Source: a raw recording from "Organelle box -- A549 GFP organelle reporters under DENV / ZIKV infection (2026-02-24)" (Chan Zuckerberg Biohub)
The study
Live A549 human lung adenocarcinoma cells, each well carrying one GFP-tagged organelle marker (MAP4, TOMM70, VPS35, ATG101, RAB11A or PEX3), were imaged in 3D every 6 h on a spinning-disk confocal. There were four conditions: two uninfected replicate wells, one with Dengue virus and one with Zika virus. The collection allows organelles and cell shape to be compared with and without infection.

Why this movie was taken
It is one field of the uninfected control, well A1; no virus was added. Left panel: GFP-tagged MAP4, a marker for microtubules, as a maximum projection that may not span the whole cell depth (gamma 0.7; the brightest parts can saturate). Right panel: label-free phase of the same field, one plane, reconstructed from brightfield. Scale 0.352 µm per pixel. There are only 4 frames, at 0, 6, 12 and 18 h after the first frame, so cells can move, divide or detach unseen between them. Contrast is fixed; bleaching, drift and focus are not corrected. Fields of one well may overlap and are not independent replicates. Machine-predicted nucleus and membrane channels are not shown.

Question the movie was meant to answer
How do the MAP4 signal, cell shape and cell number behave over 18 h in uninfected cells, as a baseline for the infected wells?

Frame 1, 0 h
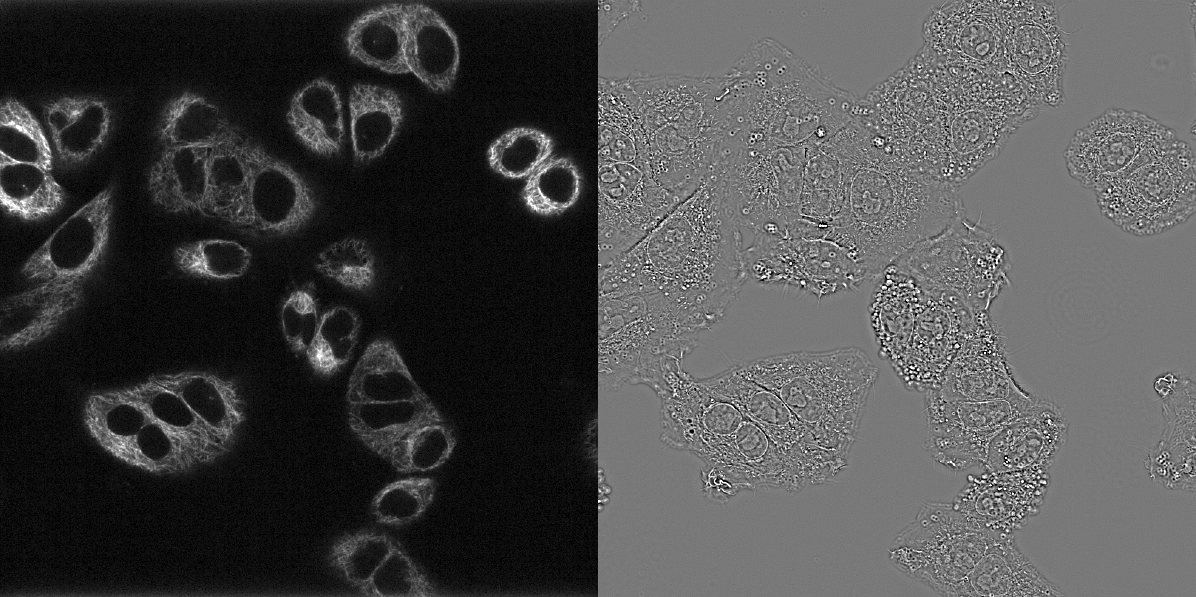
These A549 cells, a lung adenocarcinoma line, are in interphase and attached in epithelial islands, with their microtubules spread through the cytoplasm. MAP4 binds along the microtubule lattice and helps stabilise it, so the GFP tag reports polymer that carries MAP4, not all tubulin. The network positions organelles, serves as track for kinesin and dynein, and supports cell shape; in other work, MAP4 also decorates the mitotic spindle, and phosphorylation of human MAP4 at sites including S768 and S787 makes it let go of microtubules [PMC6743305].

MAP4 forms a fine mesh that wraps each nucleus and is excluded from it, leaving dark voids, most of them oval and some indented. In some cells, such as the small one below the central cluster, the mesh thickens on one side of the nucleus, probably near the centrosome or Golgi. Phase shows flat margins reaching well beyond the MAP4 signal: cells cover about half the field, the MAP4 mesh about a fifth. Microtubules in the margins may simply lie outside the projected depth. Brightness differs between neighbours, which could reflect expression, thickness or height.

About thirty nuclei can be counted, with no clear spindle or rounded mitotic cell. Several close pairs may be recent sisters. A few cells are packed with granules or vesicles, so even without virus the population is uneven. Open substrate leaves room to spread and divide, so this field can serve as a growth baseline for infection.

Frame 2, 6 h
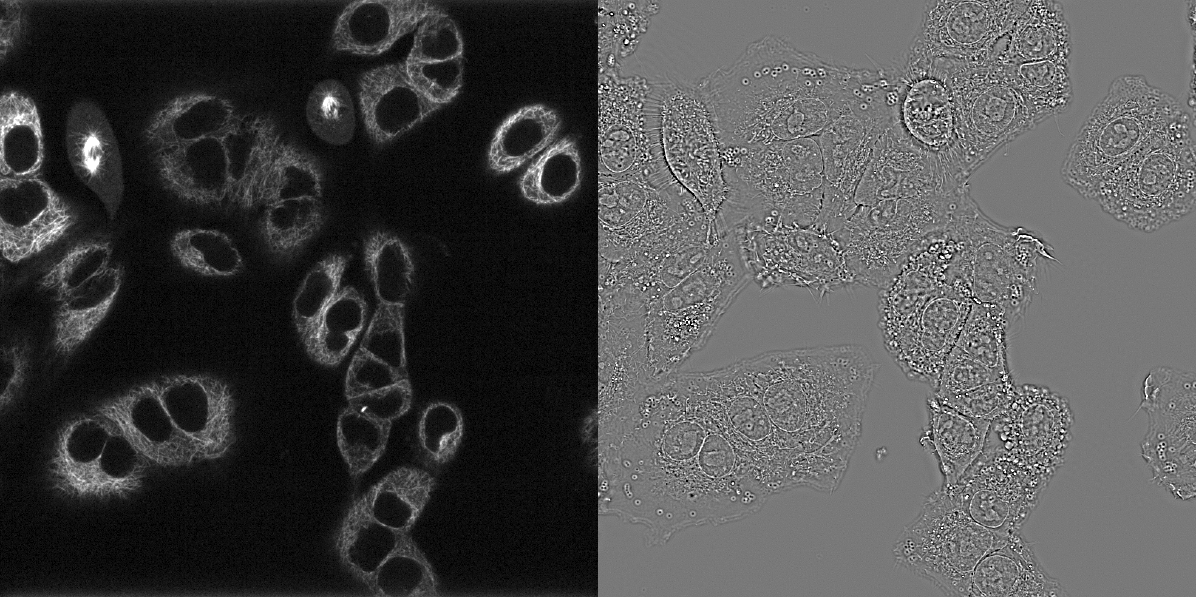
The population is cycling: two cells have entered mitosis, the neighbour of the upper-left bright pair and the left member of the upper-central pair. Each has replaced its interphase mesh and nuclear void with a compact MAP4-bright spindle in an evenly hazy cytoplasm. The haze is probably MAP4 released as interphase microtubules disassemble and mitotic kinases phosphorylate it, yet the spindle clearly retains MAP4. Dense packing of microtubules may account for much of the spindle's brightness, which saturates. Both look earlier than anaphase, though the exact stage is unclear. One has rounded up and the other remains elongated; fine fibres at their edges in phase look like retraction fibres, which keep dividing cells tethered to the substrate.

Other cells probably divided unseen. In the central column a facing pair of nuclei has apparently given way to four smaller, tightly packed ones, and a short, very bright MAP4 rod, about 2 µm long, lies at the border between two of them. It is probably part of the midbody's microtubule bundle, so those two may still be finishing cytokinesis. The elongated cell at left is replaced by two smaller cells with nuclei facing each other, and a similar pair appears at the top. The lower-left island still has four nuclei, now spread into two pairs, so its change is movement rather than division.

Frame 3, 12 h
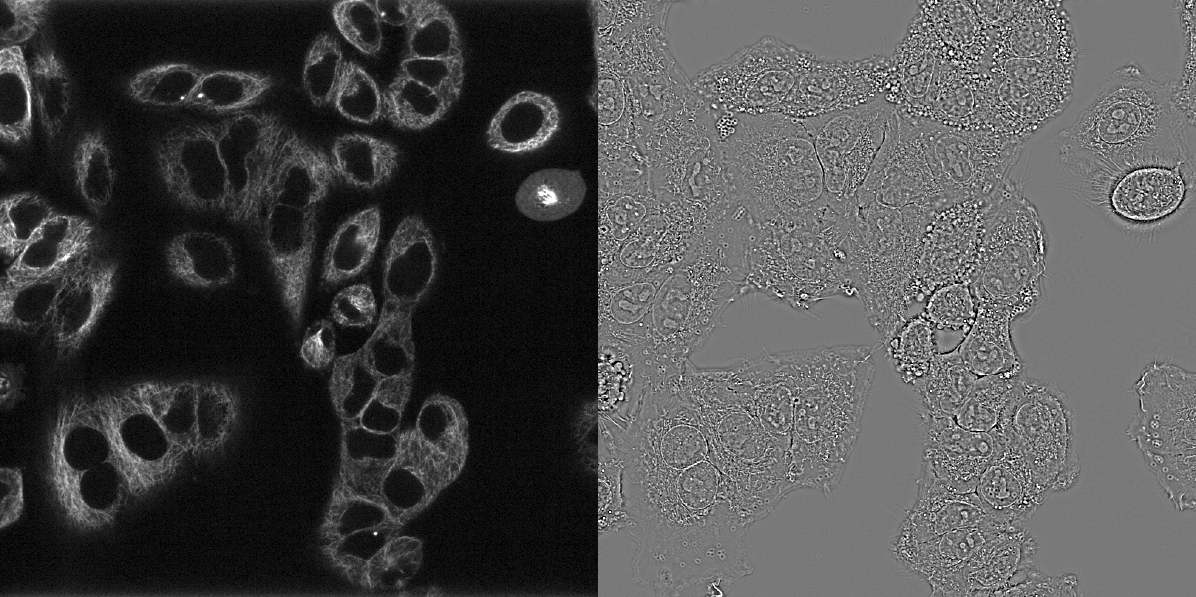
The population keeps cycling: both 6 h spindles are gone, and interphase meshes with clear nuclear voids occupy those regions, so both cells probably left mitosis and rebuilt their microtubules. Their daughters cannot be assigned with certainty across the gap. The lower-left island has gone from four nuclei to five: two smaller nuclei, with a straight cell border between them, lie where one large nucleus was, so that cell probably divided unseen.

An elongated pair at the top shows two MAP4-bright dots about 6 µm apart, flanking the shared boundary, probably remnants of the microtubule bundles on either side of the midbody, although centrosomes could look similar. A single dot in the lower cluster lies over a nucleus close to its neighbour, so there a centrosome is as likely. Beside the central column, where the granule-packed pair sat, two small, rounded cells with dense microtubules look like new daughters that have not yet spread.

In the right-hand pair, one cell has entered mitosis, rounding up with retraction fibres, a compact spindle and hazy cytoplasm, while its partner stays in interphase. If they are sisters, their cycles have drifted apart. A second raised, blebbing cell with retraction fibres is cut off by the left edge; it may be dividing, but its stage cannot be read. The small cell beside the lower column has spread, extending its mesh, so shape also changes without division.

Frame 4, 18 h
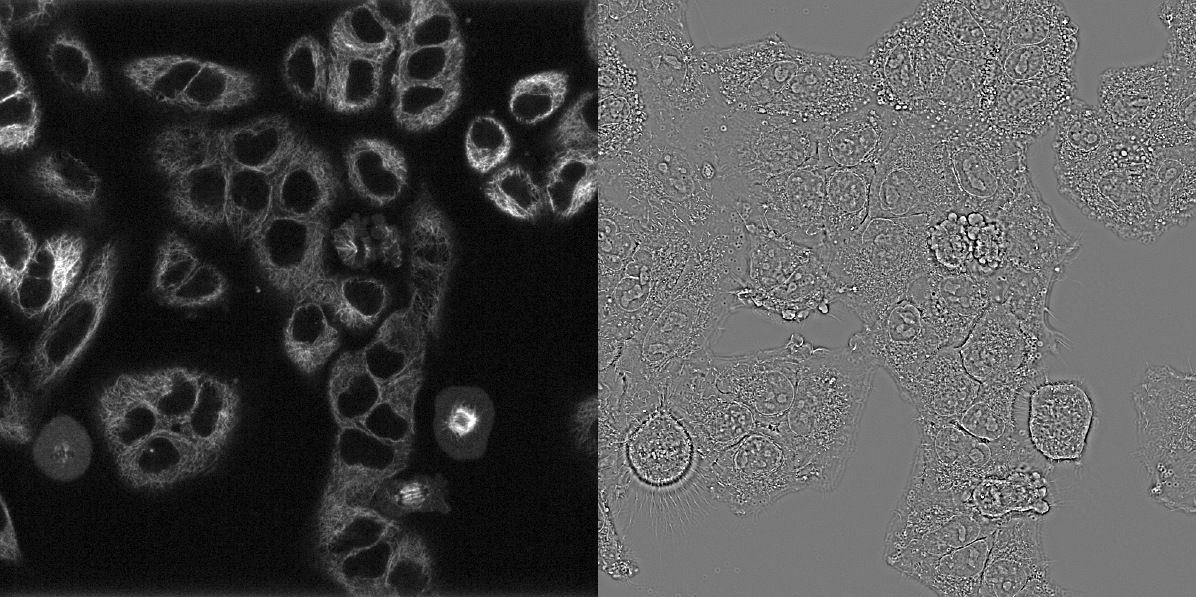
The uninfected cells are still dividing, and this frame catches several at different mitotic stages. At the edge of the lower-left island a cell has rounded up, with hazy MAP4, a faint spindle and long retraction fibres. Four interphase nuclei remain beside it, so it is probably one of the island's five cells from 12 h. Beside the lower column, another holds a bright spindle surrounding a darker centre, perhaps viewed obliquely. Just below, an elongated, blebbing cell has parallel MAP4 bundles with small dark gaps at each end, probably the central spindle between separating chromosomes in anaphase.

At the edge of the central cluster, two blebbing lobes contain fans of microtubules, with a dark bar and a bright strip between them, probably daughters in cytokinesis. In other work, polar blebs release pressure built up by the contracting ring [PMC6933522]. Apoptosis is an alternative, though the organised microtubule fans argue against it.

The two small round cells from 12 h have spread and show clear nuclear voids, supporting their reading as new daughters. The isolated cell below the central cluster now holds two nuclei with a straight border between them, so it probably divided unseen. The paired dots in the top pair are gone, as expected if midbody bundles disassembled. The right-hand mitotic cell has been replaced by a small interphase group, but cells may also have migrated in. The baseline is therefore growth and reshaping; these few snapshots cannot establish a rising division rate.

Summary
These A549 cells alternate between two microtubule states. In interphase, MAP4 decorates a mesh around the nucleus that helps position organelles and support cell shape. In mitosis, that mesh gives way to a compact spindle, with much of the MAP4 diffuse in the cytoplasm, probably because microtubules have disassembled and mitotic kinases weaken its binding.

At 0 h all the clearly labelled cells appeared to be in interphase, in islands with open substrate. At 6 h two cells held spindles, a bright MAP4 rod in the central column suggested a midbody, and new pairs elsewhere suggested unseen divisions. By 12 h interphase meshes occupied the spindle regions. Paired MAP4 dots beside one shared boundary suggested midbody remnants, two small round cells looked newly born, the lower-left island had gained a fifth nucleus, and one cell on the right had rounded up with a spindle. At 18 h the small cells had spread and the dots were gone. Two cells held spindles, one of them probably from the lower-left island, another was probably in anaphase, and a blebbing pair was probably in cytokinesis.

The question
Partly answered. Interphase MAP4 remained a perinuclear mesh in every frame, with lasting brightness differences between cells. The mesh grew from about 20% to 33% of the field. Its mean brightness fell by roughly 13%, but signal per cell-covered area stayed within about 5%, so there was no overall loss; thinner spread cells or some bleaching could explain the dimming. Its major change was the switch to spindle plus haze at 6, 12 and 18 h. Most cells stayed spread; rounding accompanied mitosis, though one 6 h cell stayed elongated. By eye, nuclei (or mitotic cells) rose from about 30 to 36, 47 and 56, and cells came to cover about 74% of the field instead of 54%. Division contributed, but so did migration across the edges, where partly visible cells became more frequent. Six-hour gaps prevent lineage tracing, mitotic timing or a reliable death count, and one field cannot show well-to-well variation or any effect of infection.

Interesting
1. Blebbing late in division: at 18 h the central lobes and the probable anaphase cell both bleb. This could be normal pressure release, or stress or apoptosis in the lobed pair. Another uninfected well shows a similar blebbing pair with a bright midzone between microtubule fans, which favours division. Confidence is fairly good for division, lower for the exact stage. Minute-scale imaging with a DNA dye and a caspase reporter would decide.

2. Unequal spindle signal: at 18 h the spindle beside the lower-left island reaches only about 3 times its cytoplasmic haze, against at least 15 times beside the lower column, where the display saturates. Its haze is the brighter of the two, so low MAP4 expression is an unlikely cause. An earlier stage, or a spindle lying outside the projected depth, fits better. Full-depth stacks with tubulin and DNA labels would separate these.

3. Closely paired nuclei: the isolated cell below the central cluster has one nuclear void at 12 h and two at 18 h, within a similar phase outline. A straight border in both MAP4 and phase separates them, so it probably divided and respread in place. The leftmost nuclei of the lower-left island are a better candidate for a binucleate cell, because they share one MAP4 mesh up to 12 h. Yet by 18 h one cell there appears to have rounded up alone, which argues against it if the tracking is right. Confidence is low; a membrane label and continuous tracking would test it.

